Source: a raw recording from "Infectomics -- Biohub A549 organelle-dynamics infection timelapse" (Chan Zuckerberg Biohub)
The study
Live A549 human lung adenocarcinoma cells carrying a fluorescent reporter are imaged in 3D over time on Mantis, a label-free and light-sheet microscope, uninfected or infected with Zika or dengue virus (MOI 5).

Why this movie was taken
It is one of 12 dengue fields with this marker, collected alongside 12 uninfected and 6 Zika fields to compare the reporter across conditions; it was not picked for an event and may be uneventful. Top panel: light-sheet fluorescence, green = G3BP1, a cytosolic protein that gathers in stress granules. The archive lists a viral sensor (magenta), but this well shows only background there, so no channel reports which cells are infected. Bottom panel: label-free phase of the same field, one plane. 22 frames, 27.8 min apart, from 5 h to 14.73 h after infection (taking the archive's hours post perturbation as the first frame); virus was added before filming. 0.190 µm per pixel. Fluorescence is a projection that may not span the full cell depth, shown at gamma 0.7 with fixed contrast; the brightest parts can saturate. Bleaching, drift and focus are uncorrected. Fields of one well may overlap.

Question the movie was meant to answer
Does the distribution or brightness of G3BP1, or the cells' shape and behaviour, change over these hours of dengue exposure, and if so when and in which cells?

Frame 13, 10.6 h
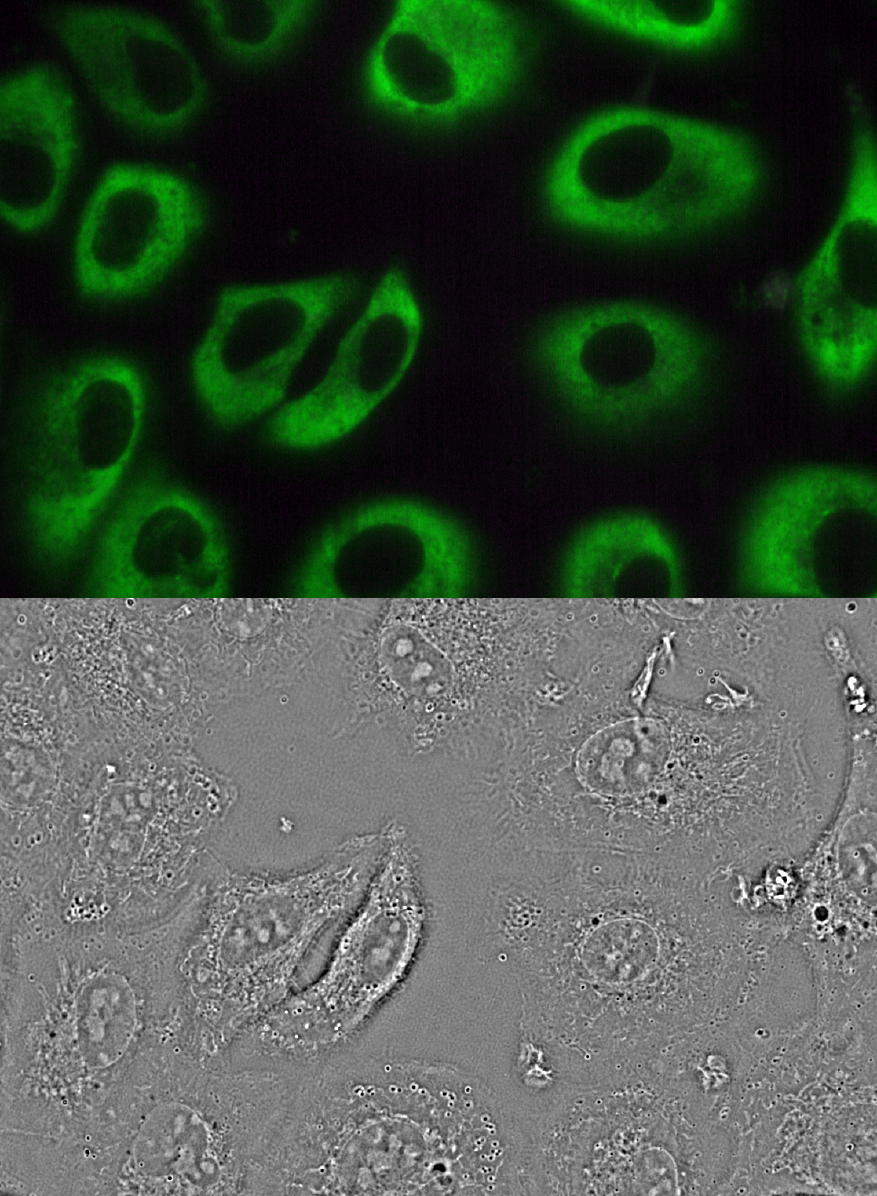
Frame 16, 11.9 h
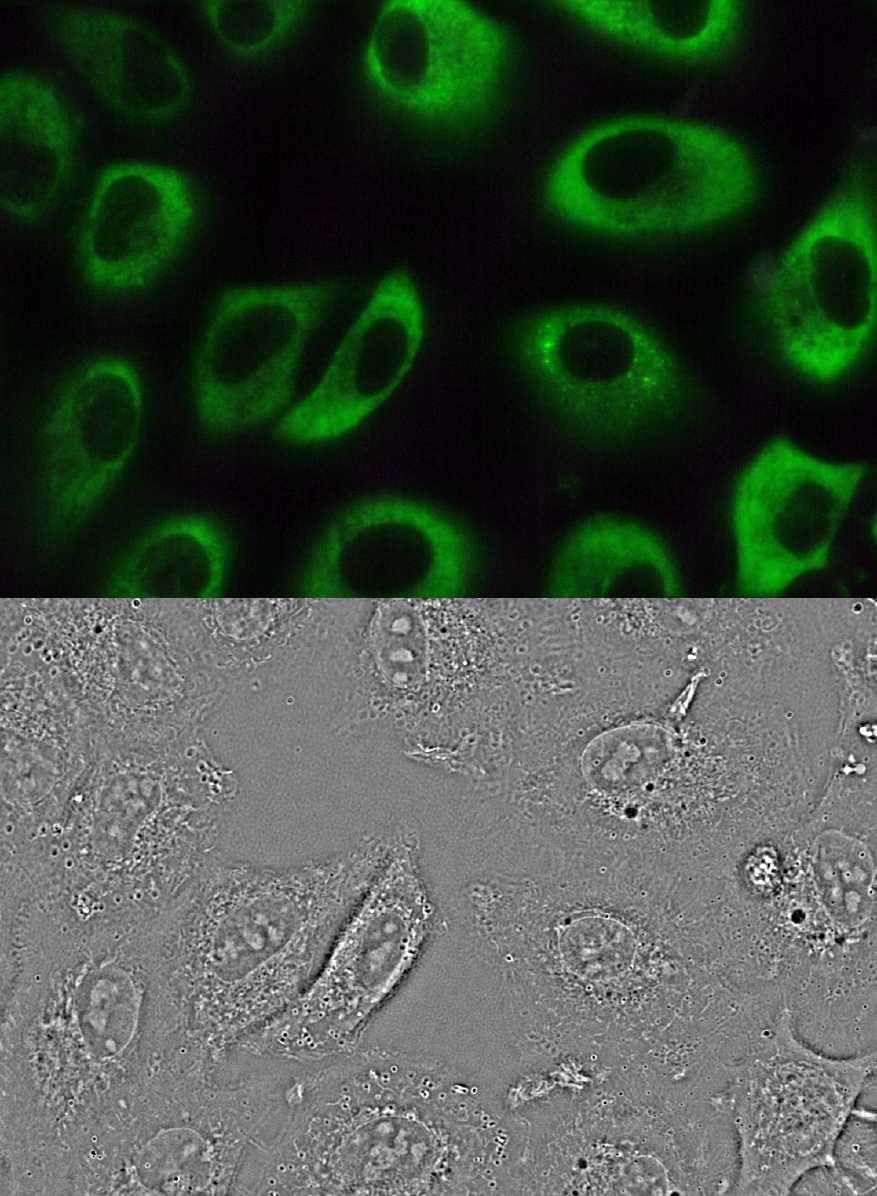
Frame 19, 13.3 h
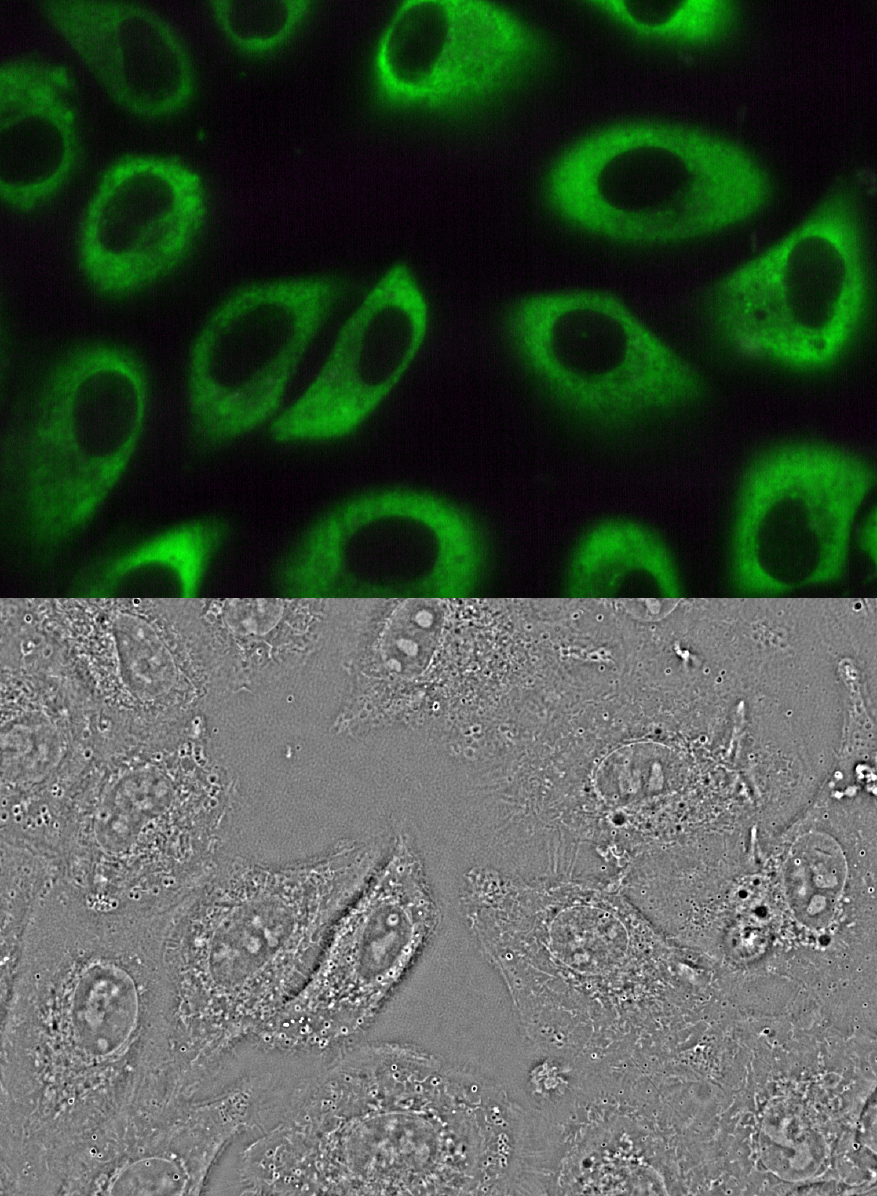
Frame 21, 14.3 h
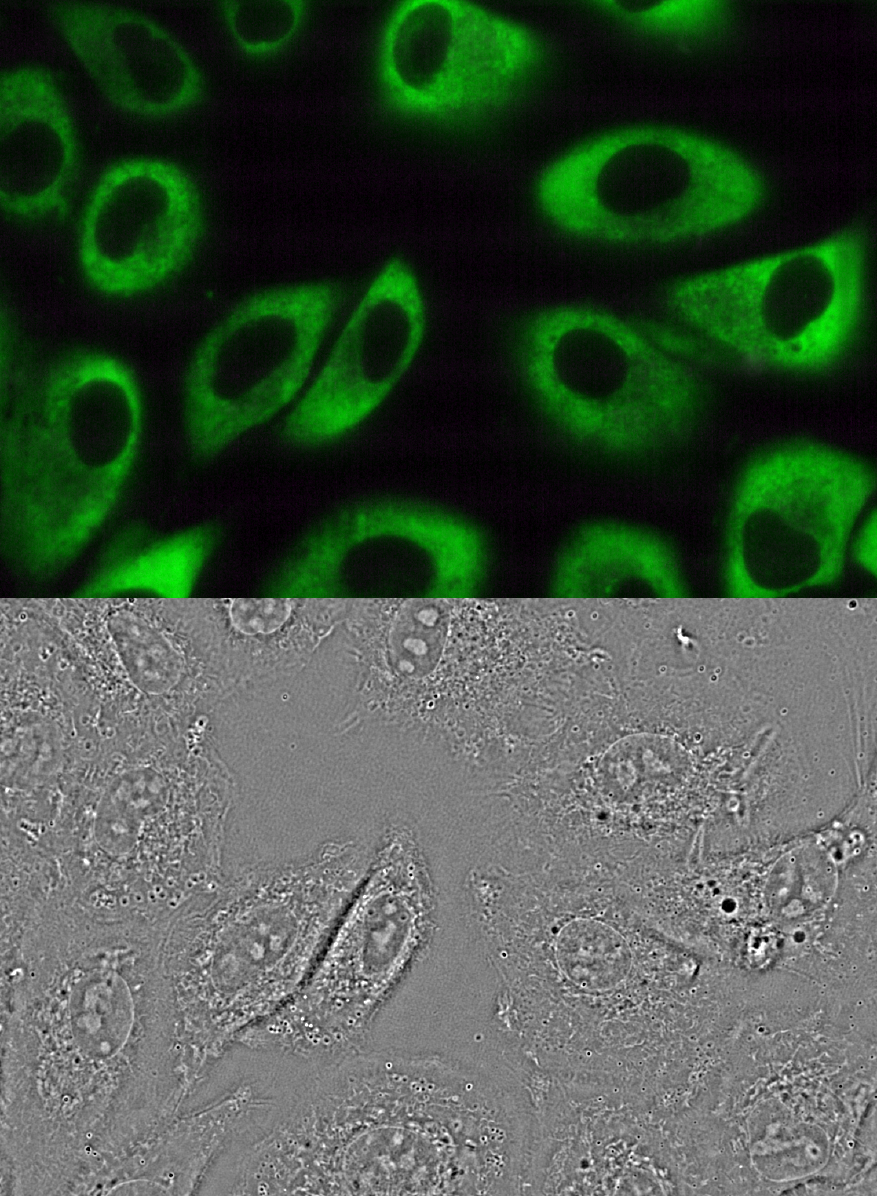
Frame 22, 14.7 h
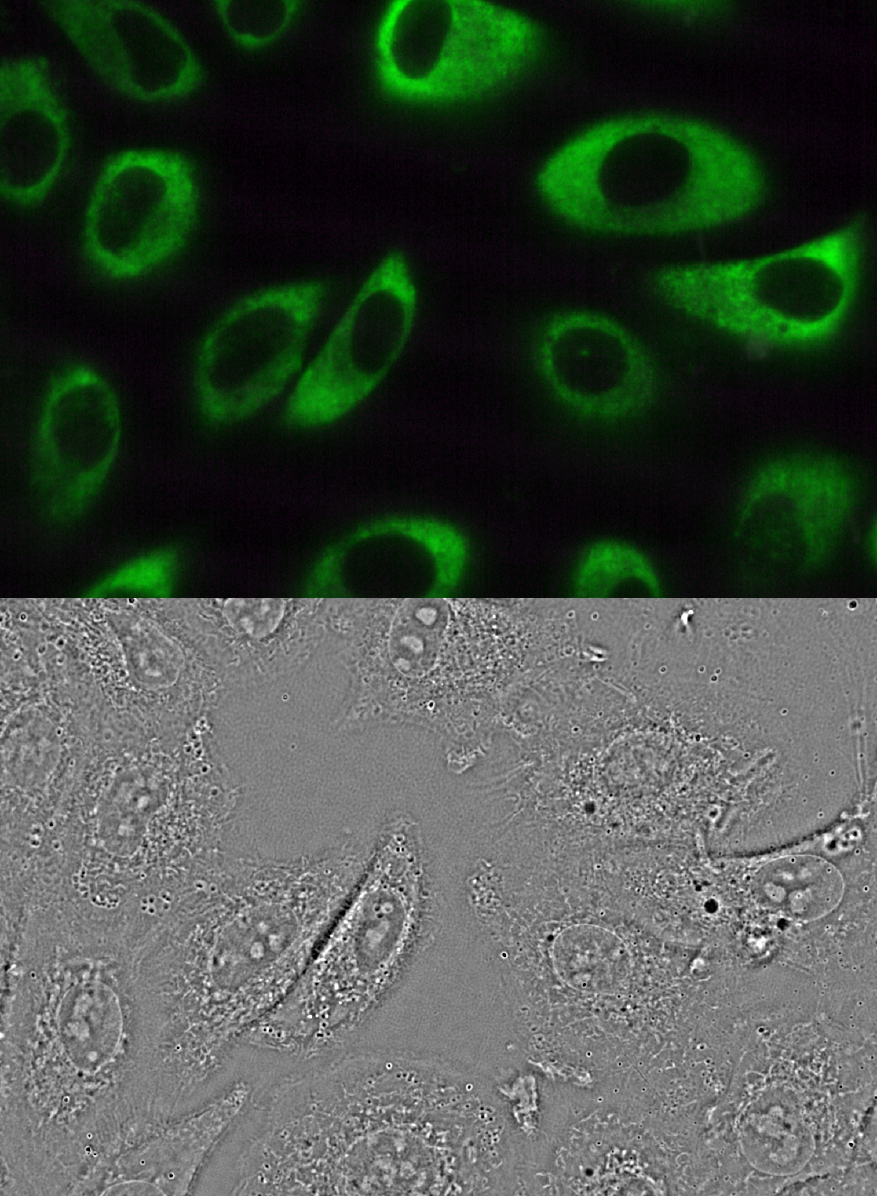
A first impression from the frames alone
One cell makes and dissolves G3BP1 granules in a single pulse of under two hours. Frames: only faint specks at 11.0 h, many perinuclear foci at 11.5 h, strongest at 12.4 h, weaker at 12.9 h, essentially gone at 13.3 h and not back by 14.7 h, while adjacent cells stay mostly diffuse. Known: G3BP1 condenses when initiation stalls, and GADD34-PP1 can reverse this; dengue often restrains granules. Inference: either this cell crossed a dsRNA-sensing threshold and then recovered or was silenced by virus, or it met a brief unrelated stress. Full reversal in one cell sharing medium and light with its neighbours makes a cell-intrinsic trigger likely.

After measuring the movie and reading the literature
One dengue-exposed cell briefly forms G3BP1 granules
In a dengue-exposed culture, 1 of 12 tracked lung cancer cells in the field clumped the stress-granule protein G3BP1 into many small dots for roughly one and a half to two hours and then dispersed them, but whether that cell was infected and what triggered the dots could not be tested.

What could not be tested comes first. This well has no infection readout, raw z-stacks are not available, no Zika field could be opened, and the control comparison is too small to decide. The cause of the pulse is therefore unknown.

The pulse itself is there. G3BP1 is normally spread through the cytoplasm and condenses when translation initiation stalls. In 1 of 12 tracked cells in this field, high-contrast spots go from 0-4 before 11.5 h to 20, 20, 28 and 13 at frames 15-18, then 2-3 at frames 19-21. A second detector agrees that it is on in frames 15-18 and off in 19-21, with 3-5% of the cell's signal in foci against under 1% either side. Saturation and repeated frames are excluded. Projection could have contributed to the apparent clearance: the target's nuclear profile widened at frame 19, and one neighbour's texture also jumped, though most did not. At frame 22, probably refocused, spots rise again to 9, so clearance is secure only to 14.3 h.

It is not unique in the dataset. In C2_001001, 4 of 9 tracks gain foci at frames 18-22; one of them, and an untracked neighbour by eye, then decline. Onsets are staggered by up to about three hours, which argues against a shock to the whole well. Two uninfected fields from one well show none in 15 tracks. Yet 5 of 33 clear cases in this well against 0 of 15 has a chance probability of about 0.14, and the calls were unblinded.

Well C4 carries the viral sensor. Its one clearly measured late-granule cell has the brightest nuclear sensor of 40 tracks, rising from early in the movie, without colour bleed-through. This suggests infection, if nuclear sensor reports infection. Against it, the next two brightest nuclei show few or no foci at their peaks, and a cell with many persistent foci has an ordinary sensor level. One cell chosen after the fact is a lead only.

So a cell-by-cell trigger is plausible, but PKR, GADD34, viral silencing or RNase L bodies, known in A549 after dsRNA, cannot be told apart here.

The record reports none of this. The nearest paper opened, Roth and colleagues, says few sporadically oscillating granules had been seen in dengue-infected Huh7 cells; the original was not opened. What remains is one timed pulse in A549, a new case of a known behaviour. The next step is blind per-cell counting across all fields, aligned to sensor rise in C4.

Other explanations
1) Brief unrelated stress in single cells, about 30%. For: no infection label in C2; 5 of 33 C2 tracks judged clear against 0 of 15 uninfected gives a one-sided probability of only about 0.14 by hand, judged unblinded and with tracks that may re-count cells; adding C4, about 6 of 73, makes it weaker (about 0.3). A neighbour divides at the time of onset (11.0-11.5 h), a possible coincidence. Against: late onsets, staggered between cells, none seen in controls. 2) RNase L-dependent bodies or RNase L-driven clearance, about 15%. For: A549 makes them after dsRNA and the foci are small. Against: no RNase L measure; PMC7008361 reports shrinkage to small bodies rather than full loss. Not separable with G3BP1 alone. 3) Foci leaving the projected slab, so that dissolution is only apparent, about 5%. For: section changed at frame 19. Against: spots fell from 13 to 2 all around the nucleus while most neighbours kept their texture; a comparable decline occurs in C2_001001 while other cells there show new foci at frame 22. 4) Noise, saturation or duplicated frames: excluded by checks.

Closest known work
Nearest opened: PMC5225315 (Roth 2017, passages opened): says the group previously found dengue 'induced few sporadically oscillating SGs' in Huh7, while fixed analysis detected none. Same: sparse, reversible granules during dengue exposure. Differs, and what is left as new: A549 with a live G3BP1 reporter and one timed pulse. PMC3873964 (Ruggieri 2012, the cited oscillation paper; NOT opened, known from its title and Roth's sentence): direct precedent for pulses. PMC7008361 (RNase L bodies; passages opened): small G3BP1 bodies in A549 after dsRNA, RNase L-driven granule shrinkage, mentions GADD34-driven periodic disassembly; dsRNA lipofection rather than dengue in the passages read. PMC13431589 (2026 review; passages opened): dengue interferes with granule assembly. PMC6613768 (Zika; abstract only): infection disrupts arsenite-induced granules.

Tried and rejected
A check returned no output and is not used. A whole-field spot count fires on nuclear rims and texture and did not separate the visible case, so it was replaced by masked per-cell contrast and skewness, which does. Raw skew >0.7 hits were 1 of 12, 4 of 9, 2 of 12 and 7 of 40 tracks in the four dengue fields and 0 of 4 and 0 of 11 in controls; the 2 in C2_002001 and 6 of the 7 in C4 were judged, unblinded, to be few-spot, persistent or perinuclear signals and not pulses. Nuclear patch for the second C4 cell missed its nucleus. No source paper found. Zika field refused.

